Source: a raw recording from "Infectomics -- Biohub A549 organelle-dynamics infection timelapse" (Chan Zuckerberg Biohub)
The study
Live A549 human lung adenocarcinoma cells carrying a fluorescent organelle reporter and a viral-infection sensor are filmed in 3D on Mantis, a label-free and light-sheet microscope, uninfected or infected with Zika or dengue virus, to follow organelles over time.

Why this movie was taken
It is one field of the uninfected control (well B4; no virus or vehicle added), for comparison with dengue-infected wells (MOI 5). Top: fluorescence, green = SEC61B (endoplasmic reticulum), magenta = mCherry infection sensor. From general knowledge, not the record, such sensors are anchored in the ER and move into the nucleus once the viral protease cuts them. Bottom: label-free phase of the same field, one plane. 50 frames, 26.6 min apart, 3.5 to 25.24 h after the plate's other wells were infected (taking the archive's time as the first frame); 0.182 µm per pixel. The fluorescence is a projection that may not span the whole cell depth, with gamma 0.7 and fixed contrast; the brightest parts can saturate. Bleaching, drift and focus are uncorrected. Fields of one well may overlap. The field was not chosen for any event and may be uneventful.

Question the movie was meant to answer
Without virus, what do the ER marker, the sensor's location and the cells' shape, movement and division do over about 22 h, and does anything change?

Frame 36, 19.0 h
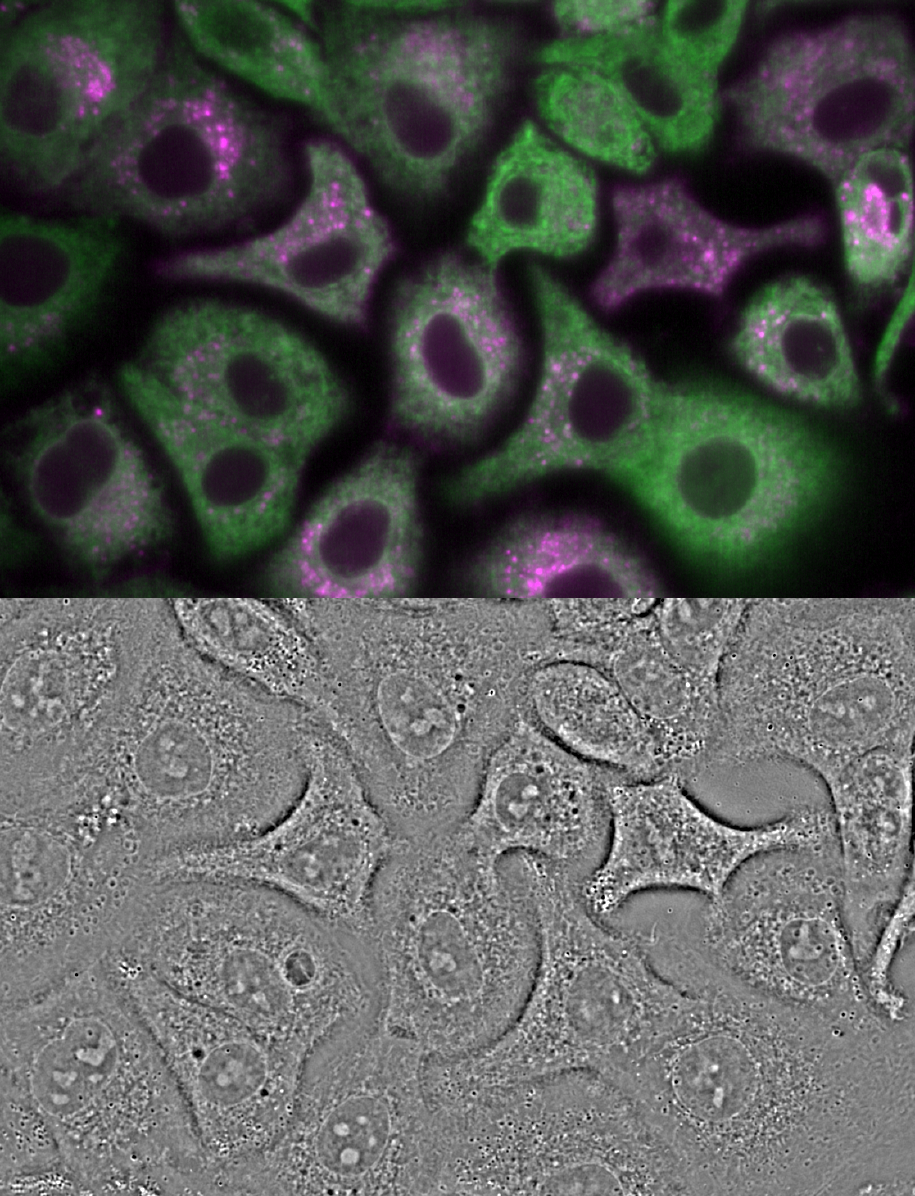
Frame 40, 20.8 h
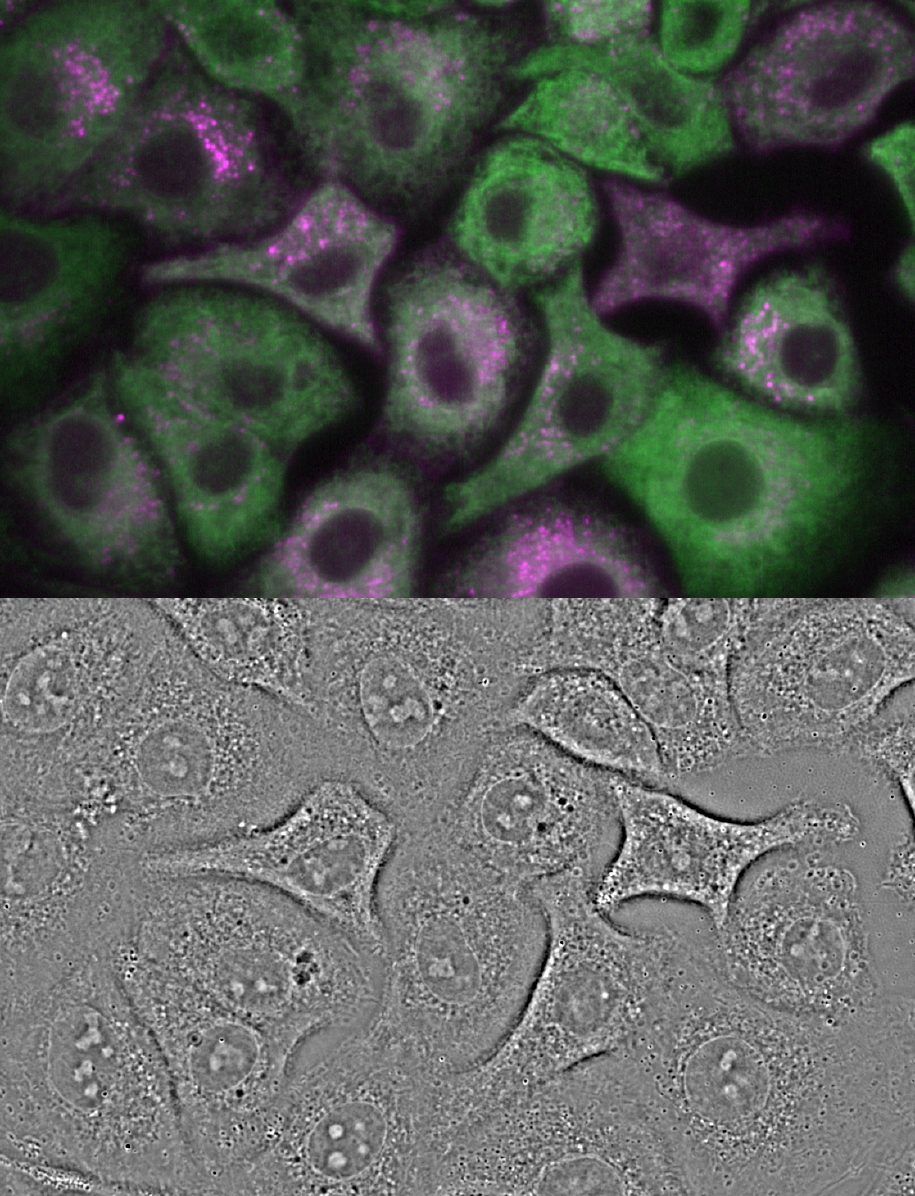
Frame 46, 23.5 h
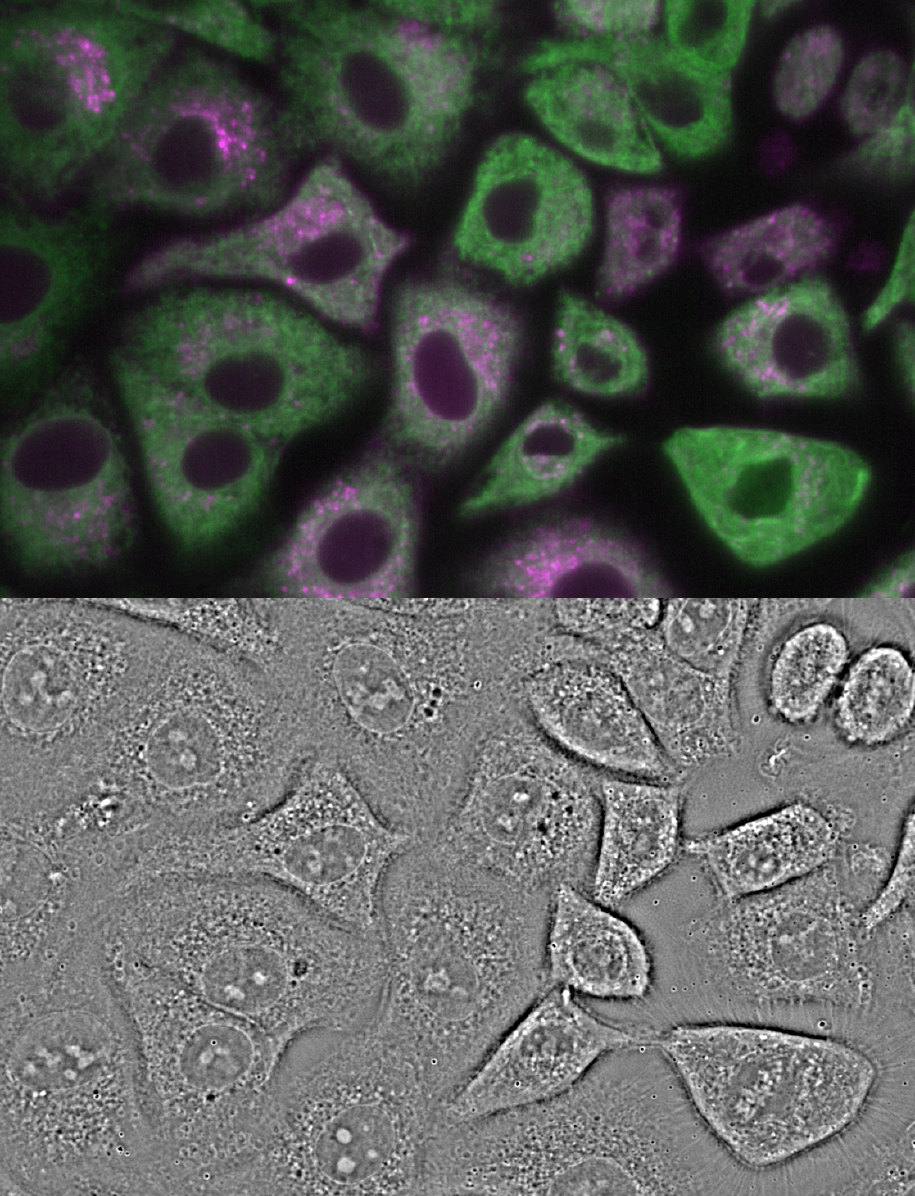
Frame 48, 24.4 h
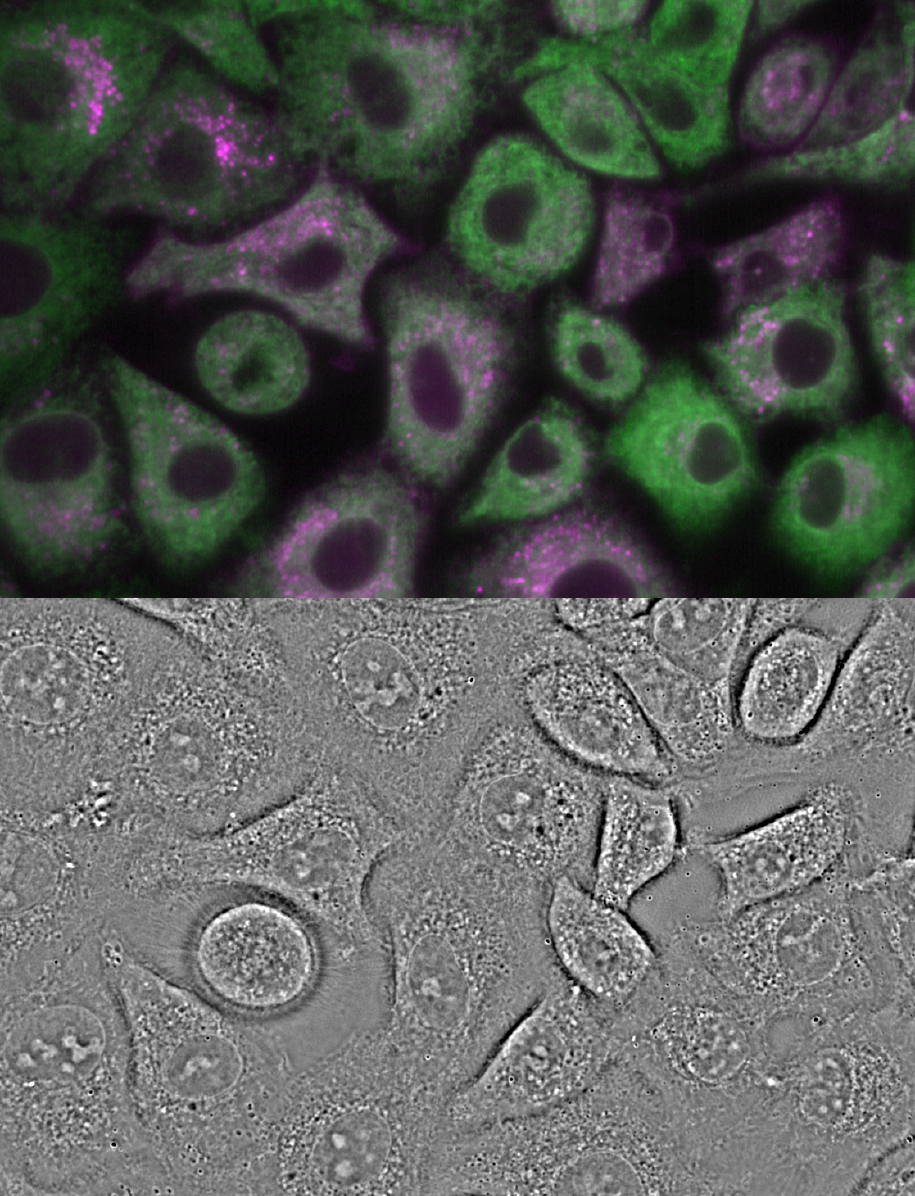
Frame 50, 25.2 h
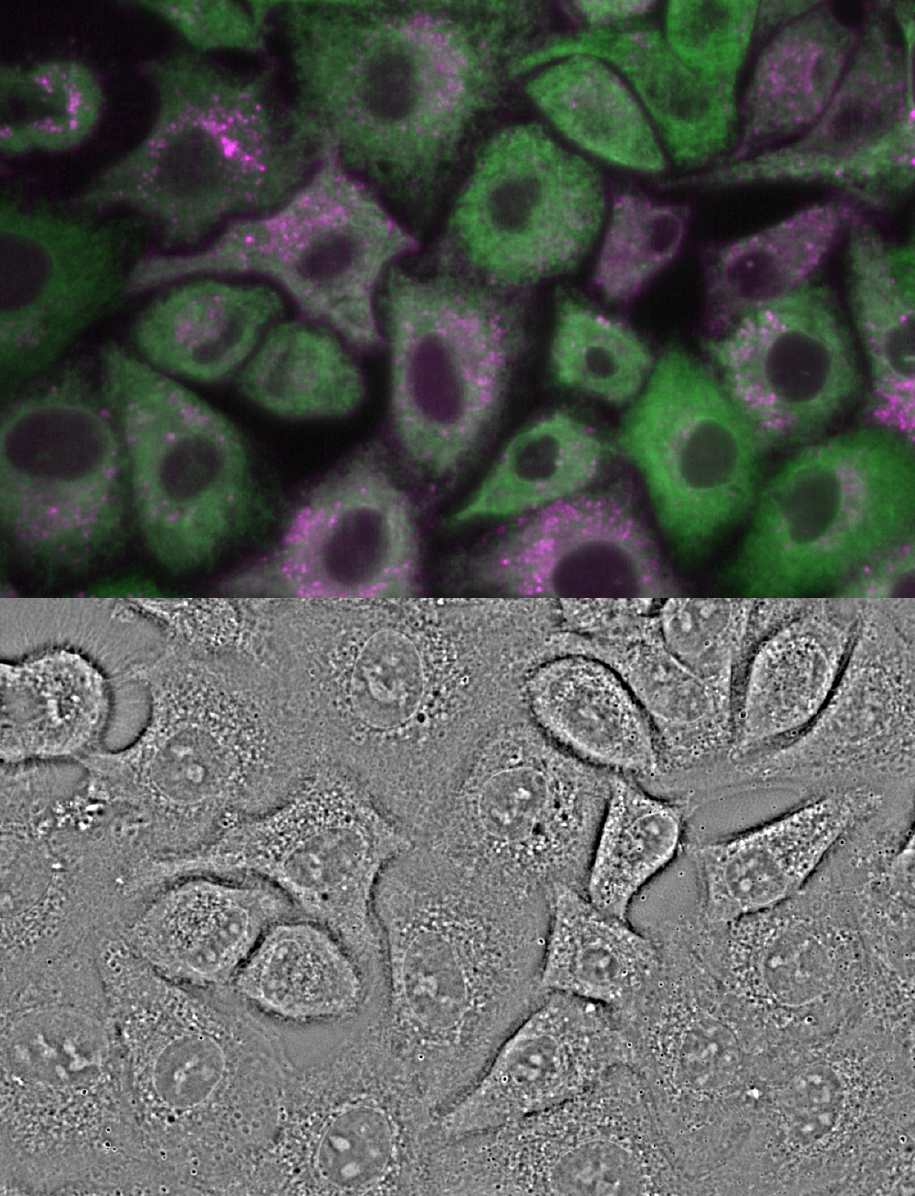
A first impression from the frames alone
Daughters re-extend to the mother's old corners, so interphase shape seems to be remembered through rounding. Seen: before mitosis the four-cornered cell is held on a long arm pointing into the gap and two left-hand corners, and the triangular cell on a long tail. After rounding and division (22.1-22.6 h), one four-cornered daughter regains a tip close to the old arm tip, and its sister takes an angular outline near the two old left corners. The lower triangular daughter regrows a tail by 23.0 h that ends close to the mother's old tail tip and is still there at 25.2 h. Established: mitotic cells can keep retraction fibres and residual integrin contacts that guide respreading. Inference: the footprint is split between sisters, each inheriting the half on its own side, so spindle orientation along the long axis would pass a polarity template to each daughter. The notes covered division orientation but not this reuse of corners. Positions are judged by eye and only two mothers show it clearly.

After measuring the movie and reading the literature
Daughter cells often respread towards their mother's old corners
In four of six lung-cancer cells checked, the two sisters put their first points back closer to their mother's old corners than chance would, in two of them along thin fibres left on the dish, which is a known way for cells to reuse their footprint.

First, what could not be tested: no adhesion marker, no fibre cutting, frames 26.6 min apart, and corners marked by hand without blinding. Two of six mothers went against the claim.

Two neighbouring uninfected A549 cells divide near 22 h. With stage drift removed using dust, the daughters of the four-cornered cell put first tips 1.7 and 3.7 um from the old arm tip and lower-left corner; the triangular cell's daughters end 3.3 um from its upper corner and 6.7 um short of its old tail tip. The arm itself is not rebuilt. So the observation stands for 2 of 2 mothers named, although only one of the four tips is significant alone.

Geometry explains much of it. By outline, both mothers divide within 1-3 degrees of their long axis. Mirror images that keep this axis overlap the mother nearly as well as the real daughters (0.67-0.71 against 0.77; 0.76-0.82 against 0.87), and later slightly better, as overlap fades. A crude corner-line axis gives larger errors, 17-18 degrees here and 56 in one other mother.

Tips show more than geometry. Over six mothers in four movies they lie 4.6 um from a corner against 9.2 um for outward rotations (p 0.0002). This survives masking directions filled by neighbours (p 0.0012 or lower), leaving out any one mother, and 10 px marking error. But the effect comes from 4 of 6 mothers. One of those four was not seen fully round. One of the two failures has clear fibres. Fully rounded mothers outside the main movie give only p 0.08. 

Free space therefore does not account for the pooled result, though it weakens single cases, and the mask is a simple brightness threshold.

At frame 43 thin retraction fibres run along the vacated arm and tail, and the later outlines of two daughters lie over them. Phase and the fluorescence projection agree, so projection or averaging is unlikely to have made this. That fibres guide the tips is inference, about 75% likely for these two cells; lasting shape memory or inherited polarity is untested.

The record has no paper and does not mention this. Ganguli et al. (PMC7614879) state that retraction fibres are a memory of interphase shape and that daughters respread along them to re-occupy the mother's footprint, citing work back to 1993. What remains is another cell line and a small count, so the score is low.

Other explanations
1. Free space. For: A's arm points into a gap; masking neighbours weakens single cases (B lower daughter 0.42; second daughter at (680,440) 0.31). Against: pooled excess survives the neighbour-masked null (p 0.0012 or lower for all; 0.003-0.02 for main). The mask is a brightness threshold, so dim cell edges may count as free. About 35% as a contributor, 12% as whole cause.
2. Axis alignment alone: daughters of an elongated mother fall near its old ends. For: axis-keeping mirrors overlap nearly as well and later better. Against: outward-only tip test. About 20%.
3. Incomplete rounding, cytoplasm never leaving the corners: fits field_B_1_001001 f31; A and B bodies are round at f43 with only fibres outside. About 5% for A and B.
4. Chance plus unblinded choice of mothers and corners: the two daughters of a mother are not independent and N is 6. About 10%.
5. Display, projection or drift artefact: under 5%. The fluorescence projection could hide or displace thin edges by a few px, but phase (one plane) and fluorescence agree on tips and fibres; dust-corrected drift; no averaging over time; brightness scaling moves outlines only slightly. The 26.6 min sampling can miss the roundest stage and the true first protrusion.

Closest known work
Nearest, opened at passages: PMC7614879 (Ganguli et al. 2023). Same: retraction fibres give a memory of interphase shape and daughters respread along them to re-occupy the mother's footprint; MCF10A control daughters take the mother's shape (Fig 1E and Jaccard index in Fig 1I-J, by the text), and Ras-V12 severs fibres, misaligns spindles and reduces this. Differs: MCF10A, induced Ras, no corner-by-corner split between sisters in the passages read. It cites, not opened: Cramer & Mitchison 1993, Mali et al. 2010, Dix et al. 2018, Lock et al. 2018, Thery et al. 2005. 
PMC7521479 (not opened, abstract): long-axis division has been attributed to retained adhesions and fibres. 
PMC4910015 (not opened, abstract): adhesion geometry guides the spindle through caveolin-1. 
PMC7619237 (opened at passages): 'isomorphic' divisions keep shape through mitosis; relevant to the mother that did not round. 
PMC6122981 (opened): no match for respreading, fibres or footprint. 
Left as new: only another cell line and a small corner count.

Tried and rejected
Whole-image fluorescence cross-correlation for drift disagreed with dust and was rejected because cells move; phase correlation against a distant frame also failed. Watershed masks leaked for A's right daughter from f47 and B's lower daughter at f50 and were not used. A null over all rotations was too lenient and was replaced by outward-only, then neighbour-masked; under the mask one daughter at (292,267) has only 3 free directions at threshold 60 and is dropped from the pool there. Other divisions (three or four late ones in main, several in confluent B1, two near the edge of field_B_4_001001) were viewed but not scored: film end, frame edge or unreadable corners. This selection may favour clear corners. Not done: blind annotation, dengue movies, any direct test of the fibres.

